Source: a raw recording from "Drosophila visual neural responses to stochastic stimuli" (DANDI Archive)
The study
The authors altered ion channel expression in single neuron types of the fruit fly motion-detection circuit, to ask how the timing of excitatory and inhibitory inputs to the direction-selective T4 (light edges) and T5 (dark edges) cells sets the speed tuning of motion detection. Mi1 is a medulla neuron that excites T4.

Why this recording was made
It is one of many raw recordings collected to compare visual responses between manipulated and control flies; this set also includes control and slowpoke-RNAi flies. Here a living female fly overexpresses the potassium channel slowpoke in Mi1. Two-photon imaging (930 nm excitation) of Mi1 neurons in the optic lobe; GCaMP6f brightens as calcium rises. One greyscale fluorescence panel. The session used visual stimuli, but what was shown in this clip and when is not stored. Excerpt of raw frames 10137-10916 of 11576, four averaged per movie frame: 195 frames, about 0.31 s apart, 0 to 59.69 s of clip time, assuming 13 Hz (the series header says 3 Hz, taken to be an error). Averaging hides faster changes. Fixed contrast, gamma 0.9, 1 px smoothing, enlarged 2x; scale and orientation unknown. Frames appear already motion-corrected, which can leave black margins and jumps; bleaching is uncorrected. Horizontal stripes or uniform background flicker are probably stray stimulus light. The clip was not chosen for its content and may be uneventful.

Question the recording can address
Does Mi1 fluorescence change during the clip and, if so, where, when, and together or separately across the field?

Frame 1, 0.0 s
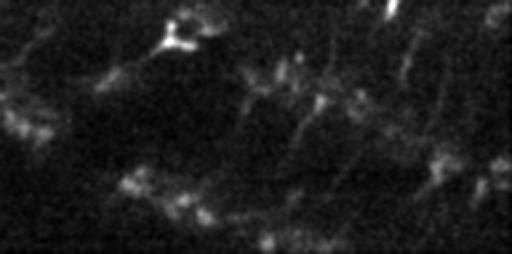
Mi1 neurons form a repeating array in the medulla of the fly's optic lobe, one per column and so one per point in visual space. From other work, Mi1 gets its main input from the lamina neuron L1, whose glutamate inhibits it; light hyperpolarises L1, so Mi1 is released from inhibition, depolarises and admits calcium. Its arbors lie mainly in layers M1, M5 and M9/10, and in M10 its acetylcholine excites T4 dendrites. Slowpoke is the BK channel, a potassium channel opened jointly by depolarisation and calcium. Extra copies should hasten repolarisation and probably shorten or shrink Mi1's responses, altering when excitation reaches T4.

The labelled arbors here sit in clusters along at least two oblique bands, probably medulla layers, with thin neurites running between and across them as expected for columnar cells. The bands cannot be named with certainty without a known orientation. Most arbors show modest GCaMP6f signal, while a forked branch and a short neurite segment at the upper edge are far brighter. That could mean higher calcium, but equally more indicator or thicker processes in the focal plane. One frame cannot separate these, so it serves as the reference, not as evidence of rest or response.

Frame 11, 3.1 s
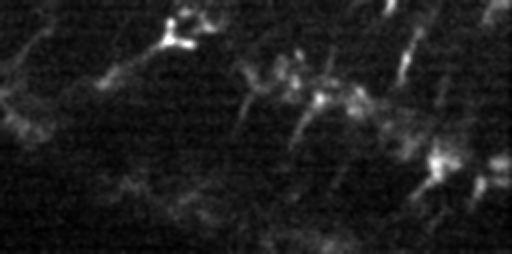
Mi1 calcium appears to rise and fall at different times in different arbors, as expected if each column follows light at its own point in visual space. In the lower band, two terminal clusters brighten by 0.6-0.9 s, while the terminal beside them dims and brightens again at 1.5 and 2.5 s. All three are faint by 3.1 s. Arbors in the upper band brighten late and unevenly, most clearly the cluster second from the far end, which with its oblique neurite is brightest at 3.1 s; the outermost cluster rises less.

The background fluctuates throughout while the tissue keeps its position, so a flickering display is probably driving these columns. Release from L1 inhibition followed by its return could produce the transients, with BK current perhaps hastening the decay, but without a stimulus record or a control that is a guess. The dip at 2.2 s, shared by both bands, falls in the darkest background frame, yet a nearly equal one at 0.9 s brings no such dip, so that link is weak. The forked branch barely changes, but it is partly clipped.

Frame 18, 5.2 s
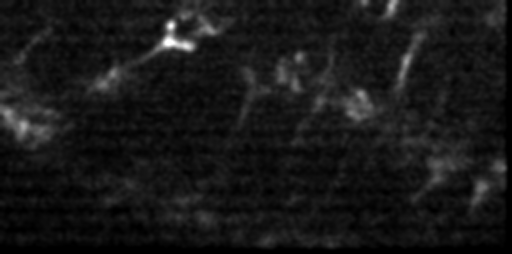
Mi1 calcium probably falls in most columns as the display stops flickering, but not at one speed, so the columns still do not act as one unit. From about 3.4 s the background holds nearly steady at the same mean level and faint stripes appear. The cluster second from the far end peaks at 3.1-3.4 s, holds to 4.0 s, then fades until only a faint arbor remains at 5.2 s; the outermost cluster peaks slightly later, near 3.7 s. A mid-band arbor with a descending neurite fades sooner, mostly by 4.3 s, yet the cluster beside it keeps much of its signal. At the end nearest the fork, another arbor brightens at 4.9-5.2 s. The lower band stays faint.

Mi1 in other work responds to light increments (PMC6845231), so a steady display would leave little to drive it, and L1 inhibition could return. The slower cluster's decline takes nearly 2 s, longer than GCaMP6f usually needs to report a brief calcium spike ending, so calcium entry there may taper off; an abrupt BK-driven cutoff is not evident. The field shifts from about 4.3 s, so focal drift could add to the later fades, but not to those that began before it.

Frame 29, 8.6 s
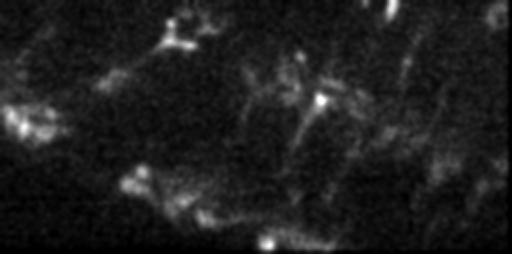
Mi1 terminals along the lower band probably take up calcium nearly together after several quiet seconds, soon after the display starts flickering again. They stay faint to 7.4 s, and the background begins to fluctuate at about 7.7 s. One mid-band terminal and another at the lower margin brighten at 8.0 s, and by 8.6 s the whole row is bright, including a lobed terminal that was barely visible before. In the upper band, an arbor and its descending neurite follow the same course, while the cluster beside it has faded since 5.2 s. The arbor at the end nearest the fork, after a small rise and fall at 6.5-7.1 s, climbs too.

Light increments within the flicker, silencing L1 and releasing Mi1 in several columns, would explain such a rise, and GCaMP6f is fast enough to report it. A change of focus may contribute, because fine processes come into view at 8.6 s while the fork dims. But the tissue returned to its reference position at 7.7-8.3 s, when the rise began, and had held that position earlier without the row being dark, so position alone does not set these signals.

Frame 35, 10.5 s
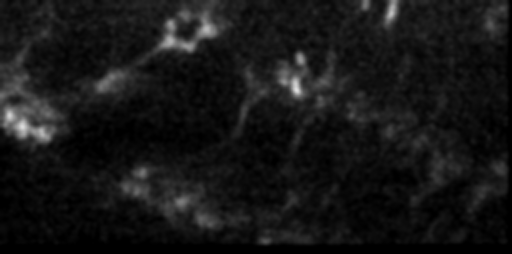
One Mi1 arbor, at the end of the field nearest the forked branch, probably takes up calcium out of step with most of the lower band. It brightens from 8.6 s, peaks around 9.2 s, where its brightest parts are clipped, and by 10.5 s has lost roughly half of its rise, all its lobes changing together, as expected if they share one membrane potential. Meanwhile the first two lower clusters and the mid-band arbor with its descending neurite fade by 9.2-9.5 s, but the third lower cluster keeps its signal. The row is bright again at 10.2 s; the terminal at the lower margin is by then partly cut off by displacement of the field.

The display is flickering, so different columns may be following different local light, with BK current perhaps helping to end each rise. Tissue movement weakens that reading: the field is displaced from 9.2 s, and the far side of the fork strengthens gradually from 8.9 s until fork and far side together look like a ring. At 10.5 s nearly all arbors dim as the background falls to its darkest in the interval, which a shared drop in light would produce.

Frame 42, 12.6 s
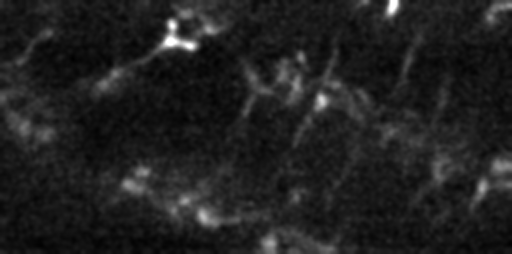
Mi1 terminals in the lower band keep flickering up and down while the arbor nearest the fork loses its signal, and returning tissue movement makes part of this hard to read. The ring gives way to the bright fork by about 11.4 s as the displaced field moves back, and it is in place from about 12.3 s. Fine neurites crossing the upper band sharpen by 12.6 s. A varicosity on one descending neurite and an arbor at the far end brighten gradually from 11.1-11.7 s, which may be processes entering focus or calcium rising.

The arbor nearest the fork stays bright until 11.1 s, then fades unevenly. The lower terminals share its dips at 11.7 and 12.3 s and its partial rebound at 12.0 s, as common input or brief movement would produce. At 12.6 s they part: the lower row recovers while that arbor keeps fading. The background still fluctuates, so columns following different local light could do this, and the last separation occurs without a shift of the field. BK current cannot be judged.

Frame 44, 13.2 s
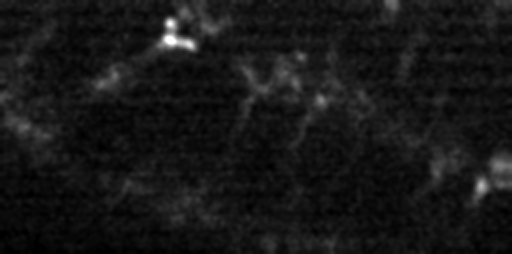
Mi1 terminals along the lower band lose most of their signal within about 0.6 s, probably because calcium falls as the display stops flickering. At 12.9 s they are much dimmer but keep their outlines, while the mid-band cluster stays comparatively bright; by 13.2 s they have almost gone. The background, which had been fluctuating, settles at a steady level between these frames. Mi1 is an ON cell in other work (PMC6845231), so without light increments L1 inhibition would persist and calcium entry would end; GCaMP6f decays fast enough to report it. BK current might speed such repolarisation, but that is a guess.

The outermost cluster at the far end does not follow: it keeps its signal, so the columns are not all losing drive. No displaced margin appears in these frames and the fork persists, which argues against a large in-plane movement. The long neurites and the upper-edge neurite do dim, and the fork is clipped, so a small change of focus may add to the loss without being its main cause.

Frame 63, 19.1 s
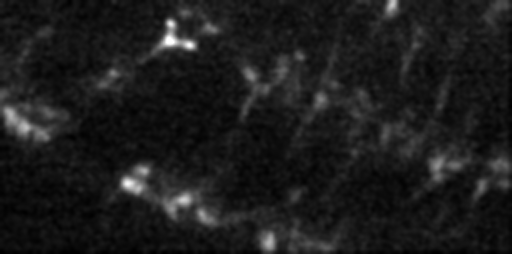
Mi1 calcium probably rises and falls in the outermost cluster of the upper band while the lower terminals stay faint. From 13.2 s this cluster and its neurite brighten over about 1 s to a peak at 14.2-14.5 s, then fade to a modest level by 16.0 s. The cluster beside it hardly joins in, brightening only at 19.1 s, when the outermost one is dim. The rise comes as the background turns steady and stripes appear, and no margin is displaced until 15.7 s, so calcium explains it better than movement. This column may be responding to the end of the flicker or to local light that outlasts it; the frames do not say which. Its decay over 1-2 s gives no sign of an abrupt BK-driven cutoff.

The lower row stays weak through 16.9 s, at first with the tissue in place. The background begins to fluctuate again at about 17 s, and the row becomes bright at 19.1 s together with the arbor nearest the fork. Renewed light increments releasing several columns from L1 inhibition would fit. The field shifts at 17.5-18.5 s but has returned by 19.1 s, so refocusing may add to the recovery.

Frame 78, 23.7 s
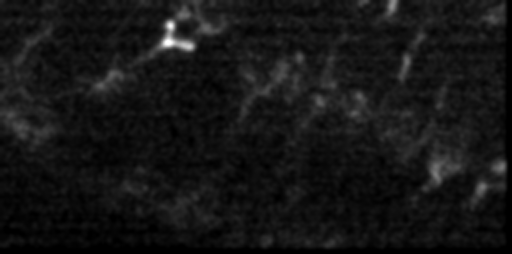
Mi1 terminals in the lower band show that the row is not a single unit, because two groups peak about 2 s apart within one period of flicker. The two clusters nearest the fork are already bright at 19.7 s, peak at 20.0 s and fade through 20.6 s to a weak signal by 21.5 s. Their neighbour and the terminal at the lower margin join briefly at 20.0-20.3 s, drop at 20.6 s, then rise to their strongest at 22.2 s, along with the cluster second from the far end in the upper band, while the first two stay modest.

Local light reaching different columns at different times could release them from L1 inhibition in this order. Fine processes change too, a neurite rising from the second cluster showing best at 19.7-20.6 s, so focus may exaggerate the contrast, but no margin is displaced at either peak. By 23.7 s nearly the whole lower row is lost. Displaced margins are present from 22.8 s, when the third cluster and lower-margin terminal are still bright, and the loss is completed as the background turns steady. Falling drive therefore probably contributes as well as movement; BK current cannot be isolated.

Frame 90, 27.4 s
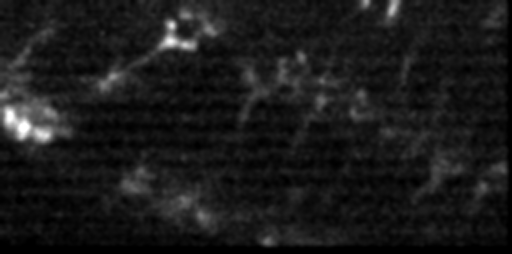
The Mi1 arbor at the end of the field nearest the fork probably gains calcium in repeated steps, while the far-end upper arbors decline. It is faint at 24.3 s, brightens at 24.9 s, falls back at 25.5 s, then rises strongly at 26.2 s and, after a small dip, is brightest at 27.4 s. Its lobes keep much the same layout and change together up to 26.8 s, while the fork and nearby process change far less, so calcium explains this better than focus. The background is nearly steady and striped throughout, so these steps are not a simple response to overall flicker. Local light change, other input or spontaneous release from L1 inhibition could produce them. BK current may contribute to the dips, but they could equally be input falling.

The lower terminals recover only weakly, from about 26.8-27.1 s. The field is displaced more strongly from 27.1 s, and by 27.4 s the fork has regained part of its ring and a second neurite appears at the upper edge. Movement therefore probably adds to that recovery and to the final brightening, but not to the main step at 26.2 s, when the field is moving back into place.

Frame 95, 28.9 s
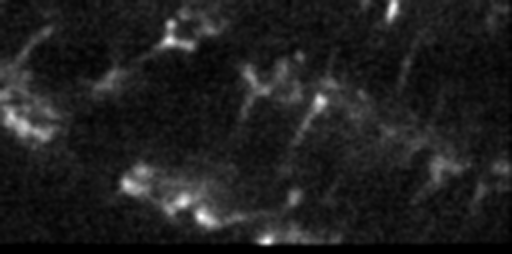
The Mi1 arbor nearest the fork probably loses calcium while the lower terminals gain it, so these columns again move in opposite directions. The arbor holds its peak to 27.7 s, then dims over about a second to a low at 28.6 s, keeping its lobed layout. Returning L1 inhibition could end its calcium entry, with BK current perhaps assisting. Background stripes, still clear at 27.7 s, have largely gone by 28.0-28.3 s as the background starts to fluctuate, so the display probably begins to flicker.

Most of the lower row rises at 28.3 s, slips back at 28.6 s and is brightest at 28.9 s. A mid-band varicosity and its descending neurite strengthen with it, as does a small terminal roughly in line below, so these may be parts of one cell. Light increments reaching those columns would fit. The field has been displaced by about the same amount since 27.1 s, so a new in-plane shift does not explain the row's rise; the thin process appearing beside the third cluster and the fork's loss of signal leave a change of focal depth possible. The shared dip at 28.6 s may be either.

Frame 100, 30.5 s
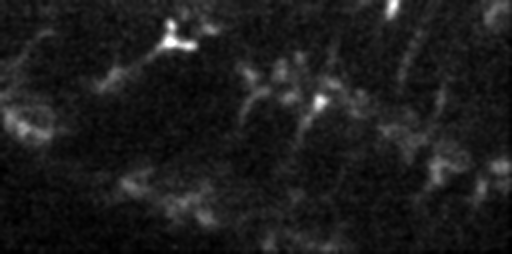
The Mi1 arbor nearest the fork probably takes up calcium again as the first lower-band terminals lose it, so the opposition between these columns continues, now reversed. The arbor's lobes brighten together by 29.2 s and stay strong at 29.5 s, while the two lower clusters nearest the fork fade in both frames. The terminal at the lower margin is already bright again at 29.5 s, so the lower row is not one unit. Local light releasing different columns from L1 inhibition would fit, as the fork and mid-band varicosity change little up to then.

The row recovers by 30.2 s, but at 30.5 s it dims sharply along with the arbor. The fork and upper neurites meanwhile brighten or sharpen, and the thin lower process disappears, so this shared drop is probably mostly movement and says little about BK current. The varicosity stays bright when the small terminal below dims at 29.5 s, which weakens my suggestion that they belong to one cell.

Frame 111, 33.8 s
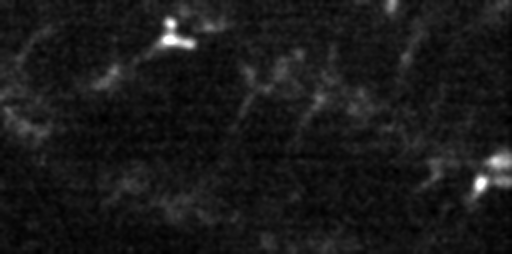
Mi1 calcium probably rises in the outermost cluster of the upper band while most other arbors lose signal, so this column again acts apart from its neighbours. The cluster is weak at 31.1 s, regains signal at 31.4-31.7 s, dips, and then climbs steadily from 32.3 s to its brightest at 33.8 s, fastest in the last 0.6 s. Its lobes and neurite keep their layout and brighten together, as connected parts of one depolarising cell might. Sustained local light holding L1 inhibition off could let calcium accumulate; no decay is visible yet in which to look for BK current's effect.

The lower row is not merely weak. The third cluster and the terminal at the lower margin brighten at 31.4-31.7 s, and the whole row rises at 32.9 s together with the mid-band varicosity, then collapses by 33.2 s. The background fluctuates until about then and is steady and striped by 33.5-33.8 s, so the row probably loses its drive as flicker ends, while the outermost cluster keeps gaining. No displaced margin accompanies these changes, which makes in-plane movement an unlikely cause, although the upper-edge neurite dims at 33.8 s.

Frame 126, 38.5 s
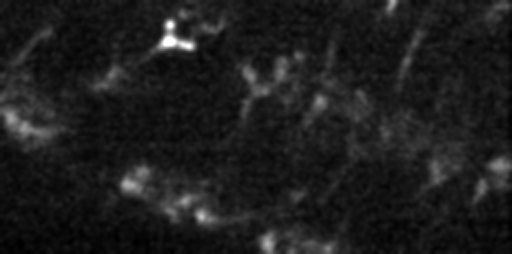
Mi1 calcium probably drains from the outermost upper cluster over 3-4 s, and the lower terminals then brighten together. The cluster drops by 34.5 s and partly rebounds at 35.4 s as the field shifts and the margin cuts into its edge, so that first dip is probably movement. It then declines to a low at 37.5 s while the fork stays bright. This is slower than GCaMP6f's usual decay, suggesting that calcium entry tapers as L1 inhibition returns. It gives no sign of abrupt BK-driven repolarisation, though nothing here tests that.

The lower row, almost absent through the steady, striped period, is bright along its length at 38.5 s, and the arbor nearest the fork and the mid-band cluster strengthen too. The stripes have largely gone by 37.5 s and the background then fluctuates, before this rise. The same order near 28 s supports a display that begins to flicker and releases many columns together. Fine neurites reappear as well, so refocusing may contribute, but the field was back in place by 37.2 s with the row still dark and shifts little at the rise.

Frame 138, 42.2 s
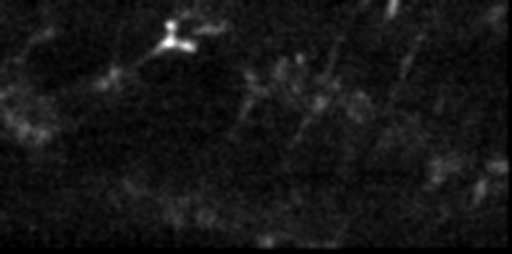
Mi1 terminals in the lower band probably complete a calcium transient. The first two clusters peak at 39.1 s, remain bright at 39.7 s and lose most of their signal by 40.0-40.3 s, before the margins are clearly displaced at 40.9 s. The third fades sooner. Returning L1 inhibition could end calcium entry this fast, perhaps with BK current assisting, though tilt may add to the loss. The background still fluctuates, so this decay is not simply the display stopping.

A thin neurite from the second cluster can be followed at 39.7-40.3 s almost to the one descending from the forked mid-band arbor, so these are probably one columnar cell. This is not the neurite of the neighbouring varicosity, whose link to the row is still untraced here. The forked arbor changes far less than its terminal, so calcium may differ between layers, or focus may.

The arbor nearest the fork dims by 39.7 s, rises in two steps at 40.6 and 41.5 s and falls by 42.2 s while the fork stays steady, favouring calcium. The third cluster and lower-margin terminal flicker with it, and the field is displaced from 40.9 s, so shared movement remains possible.

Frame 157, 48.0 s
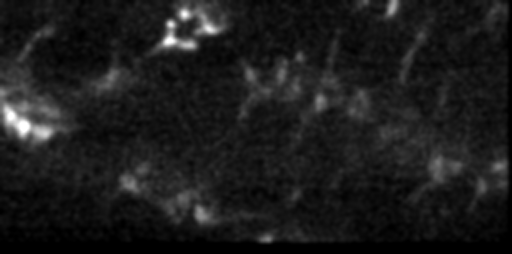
Mi1 calcium probably rises sharply in the arbor nearest the fork after several quiet seconds, with the lower terminals starting at about the same time. Through 46.5 s the arbor stays modest and most of the lower row is faint while the background is steady and striped. Arbor and first lower cluster both strengthen by 47.1 s; the arbor gains most at 47.1-47.4 s and is brightest here at 48.0 s, its three main lobes keeping their layout as parts of one depolarising cell might. The third cluster is clearly bright only at 48.0 s. The small arbor between the flaring one and the fork hardly changes, so the rise is local.

Stripes are still visible at 47.4-47.7 s and have gone by 48.0 s, so the flare begins before the display visibly changes and the display is a poor explanation for its onset. Movement fits the onset better: the margin is displaced from 46.8 s and the fork opens into a ring over the same frames. Refocusing therefore probably contributes substantially, although a comparable displacement at 40.9 s brought no such flare. No decay follows yet in which to look for BK current's effect.

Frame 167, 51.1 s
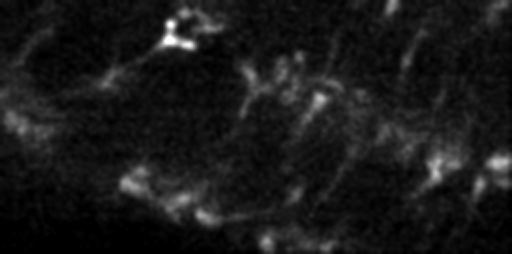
Mi1 calcium probably drains from the arbor nearest the fork over about 2.5 s, while most other columns regain signal, so the opposition between them returns. The arbor holds its peak to 48.6 s, then its lobes fade together with their layout intact. The first step, at 48.9 s, is shared with the lower row, mid-band and fork, so movement probably contributes. From 49.5 s the arbor keeps falling as the first lower clusters, the mid-band varicosity with its neurite and the far-end arbors brighten, and the small arbor beside the fork changes little.

Local light leaving one column as it reaches others would explain this through L1 inhibition. The decay outlasts GCaMP6f's usual one, suggesting calcium entry tapers; an abrupt BK-driven cutoff is not evident, though nothing tests it. Yet the displaced margin closes by 50.2 s, the ring partly reverts to a fork and fine neurites sharpen, so refocusing probably inflates the recovery and tilt may deepen the arbor's loss.

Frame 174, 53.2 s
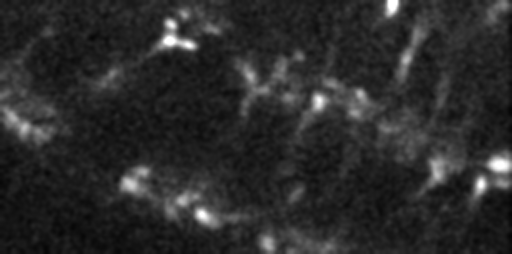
Mi1 terminals in the lower band probably go through more than one loss and recovery of calcium, and they do so in two groups. The drop at 51.4 s takes about 0.3 s and reaches the row, the arbor nearest the fork and the cluster second from the far end, so a shared fall in input or movement is possible. The third cluster and the terminal at the lower margin then flare at 51.7-52.0 s to well above their earlier level and fall back, while the first two recover little. The arbor nearest the fork brightens at 52.6 s, when the row is faint, which is hard to explain as shared input. The row rises at 52.9 s and is bright by 53.2 s.

Local light releasing columns from L1 inhibition in sequence would fit. The background brightens at 51.7-52.0 s with the brief flare, and again at 52.9-53.2 s, to its highest so far, as almost every arbor rises. That includes the outermost cluster, which roughly doubles, and the cluster and long neurite beside the varicosity. A bright display driving most columns is therefore the likely cause of the last rise, with no displaced margin to suggest movement. BK current remains untested.

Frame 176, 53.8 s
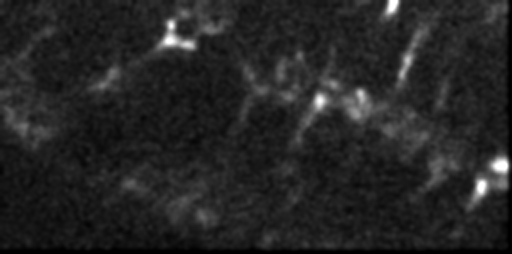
Mi1 columns part ways under a bright background: the lower terminals probably lose calcium within about 0.3 s of their peak, while several upper arbors keep theirs. At 53.5 s the lower clusters are clearly dimmer but still recognisable, and the arbor nearest the fork and the forked mid-band arbor fall with them. The varicosity, the cluster beside it, the long neurite and the outermost cluster stay near their peak through 53.8 s. The background, now steady, remains at its highest level, so the light has not gone. Different local light, or a transient response in some columns and a sustained one in others, would fit. BK current might speed the fall, but it should be raised in all these cells and cannot alone explain the difference.

The first fall comes without a displaced margin. By 53.8 s the terminals have blurred almost to nothing and margins are exposed, so tilt probably adds to this second step.

At 53.5 s the thin process beside the third cluster can be followed to the small terminal below the varicosity. That revives my suggestion, weakened at 30.5 s, that varicosity and terminal belong to one columnar cell, with the third cluster as its ending, although the gap below the varicosity is not traced.

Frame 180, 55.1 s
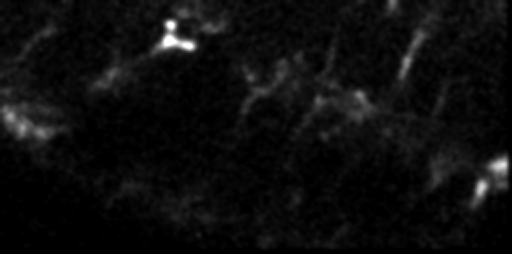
The display probably goes dark at 55.1 s, and Mi1 signals that had been sustained under bright light fall with it. The background stays near its highest level to 54.5 s, slips at 54.8 s and collapses to its lowest of the clip at 55.1 s. Over the same 0.3 s the outermost cluster, which climbs to its brightest of the clip at 54.8 s, loses about half its signal, and the cluster beside the varicosity and the long neurite also drop steeply. L1 depolarising in darkness would restore inhibition of Mi1 and end calcium entry, and lost stray light alone is too small to explain the drop. Part of the fall could be tilt, but the fork persists.

Before this, columns still change separately. The arbor nearest the fork is faint at 54.2 s, rises at 54.5 s and is bright at 54.8 s, while the lower terminals stay nearly absent; a thin process above its lobes sharpens too, so focus may inflate the rise. At 55.1 s it gives back much of it. The varicosity and its descending neurite fade mainly by 54.5 s, although the background is still bright, so falling local drive or adaptation is likelier there. BK current might hasten any of these falls, but the frames cannot isolate it.

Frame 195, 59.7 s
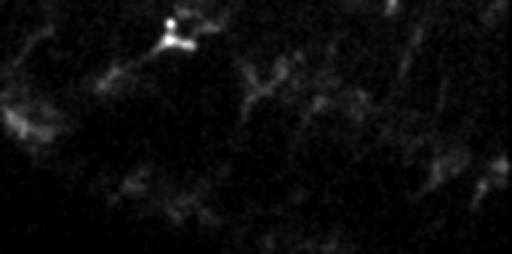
Most Mi1 columns stay quiet in what is probably a dark display. The background remains at its lowest and is the steadiest of the clip, without flicker or stripes, and the lower terminals are as faint as in the earlier steady periods, consistent with L1 inhibition holding an ON cell silent. The outermost cluster falls further by 55.4 s and the long neurite dims by 56.0 s, which continues the loss at light-off, although the field is displaced until about 56.9 s and may add to it.

The arbor nearest the fork is less silent. Its signal wavers around a moderate level, low at 55.4 and 56.6-57.2 s and somewhat higher at 58.2-58.5 and 59.4 s, changes too small to call transients with confidence. One branch of the mid-band arbor brightens modestly at 58.2-59.1 s and fades by 59.7 s with the field in place, so it is probably spontaneous or driven by something other than display light.

Over the clip, Mi1 signals change both separately and together. The lower row's shared rises keep to periods of flicker, even when the tissue is still, so they are probably driven by the stimulus; movement distorts others, above all in the arbor nearest the fork. Slowpoke's effect cannot be judged without matched controls and stimulus timing.

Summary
Mi1 columns sample points in visual space. From other work, light removes L1's glutamatergic inhibition, Mi1 depolarises and calcium enters (PMC6845231), and its acetylcholine excites T4. BK channels should help repolarise it.

Here the background light, probably stray light from the display, alternates between about 5 s of fluctuation and about 5 s of steadiness with stripes, at a similar mean level. The lower-band Mi1 terminals follow this: they brighten in the fluctuating periods (0-3, 8-13, 17-23, 28-33, 38-43 and 48-53 s) and stay faint in nearly all of the steady ones, as an ON cell driven by light increments should. Within a period the columns differ. The first two lower clusters peak at 0.9, 20.0 and 39.1 s, their neighbour and the lower-margin terminal at 22.2 s, and the cluster second from the far end at 3.1-3.4 and 22.2 s. The outermost upper cluster, a different one, peaks as flicker ends (14.2, 33.8 s) and again under a bright display (54.8 s). The arbor nearest the fork peaks near 9.2, 27.7-29.2 and 48.3 s. At 53 s the background jumps up, many arbors rise, and at 55.1 s it goes dark; most columns then stay quiet. Movement contributes to some changes, chiefly in the arbor nearest the fork.

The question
Yes: Mi1 fluorescence changes, in both bands, both together and separately.

The shared rises of the lower row are probably calcium. With the tissue in its reference position, these terminals average two to three times brighter above background in fluctuating periods than in steady ones, so displacement does not explain the difference; small changes of focal depth may still add to it. Separate changes include the outermost cluster rising at 13.2-14.2 and 32.3-33.8 s as the lower row falls or stays faint, and the two lower groups peaking about 2 s apart near 20-22 s, all without a displaced margin. The arbor nearest the fork also opposes the lower row (28.0-29.5, 49.5-51.1 s), but it is brightest when the field is most displaced and the fork opens into a ring, so its amplitude is less trustworthy. The exact stimulus and slowpoke's effect cannot be determined here.

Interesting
1. The flicker repeats about every 10 s, yet the first lower clusters, the arbor nearest the fork and the outermost cluster each repeat best at about 19-20 s, in different phases. A control fly, a slowpoke-RNAi fly and two other overexpressing flies show the same 10 s alternation of background and 10-20 s repeats in Mi1. A cycle of two stimulus conditions reaching columns differently could do this. Confidence is high for the 10 s flicker, moderate for a 20 s stimulus, since this clip holds only three cycles and movement may recur too. The stimulus log and the full recording would test it, as would confirming the frame rate.

2. The outermost cluster rises when flicker stops and remains high under steady bright light, falling when the display goes dark, while the lower terminals do the reverse or fade early. It may see a different part of the display, or respond more persistently. Confidence is low to moderate. Mapping each column's receptive field would separate these.

3. Some declines last 2-4 s (3.4-5.2, 33.8-37.5, 48.6-51.1 s) despite extra BK channels, suggesting tapering calcium entry; drift could mimic the last two. Signals fell to half in about 1.2 s on average here, against 0.9 s in one control and one RNAi clip and 0.9 and 1.5 s in two other overexpressing flies, so genotype shows no consistent effect. Confidence is low. Brief flashes and matched groups of flies would help.

4. Near 39-40 s a lower terminal rises and falls strongly while the forked mid-band arbor, probably of the same cell, changes much less. Calcium may be regulated separately in different layers. Confidence is low. Single-cell labelling with a calcium-insensitive second fluorophore and volumetric imaging would separate this from tilt.

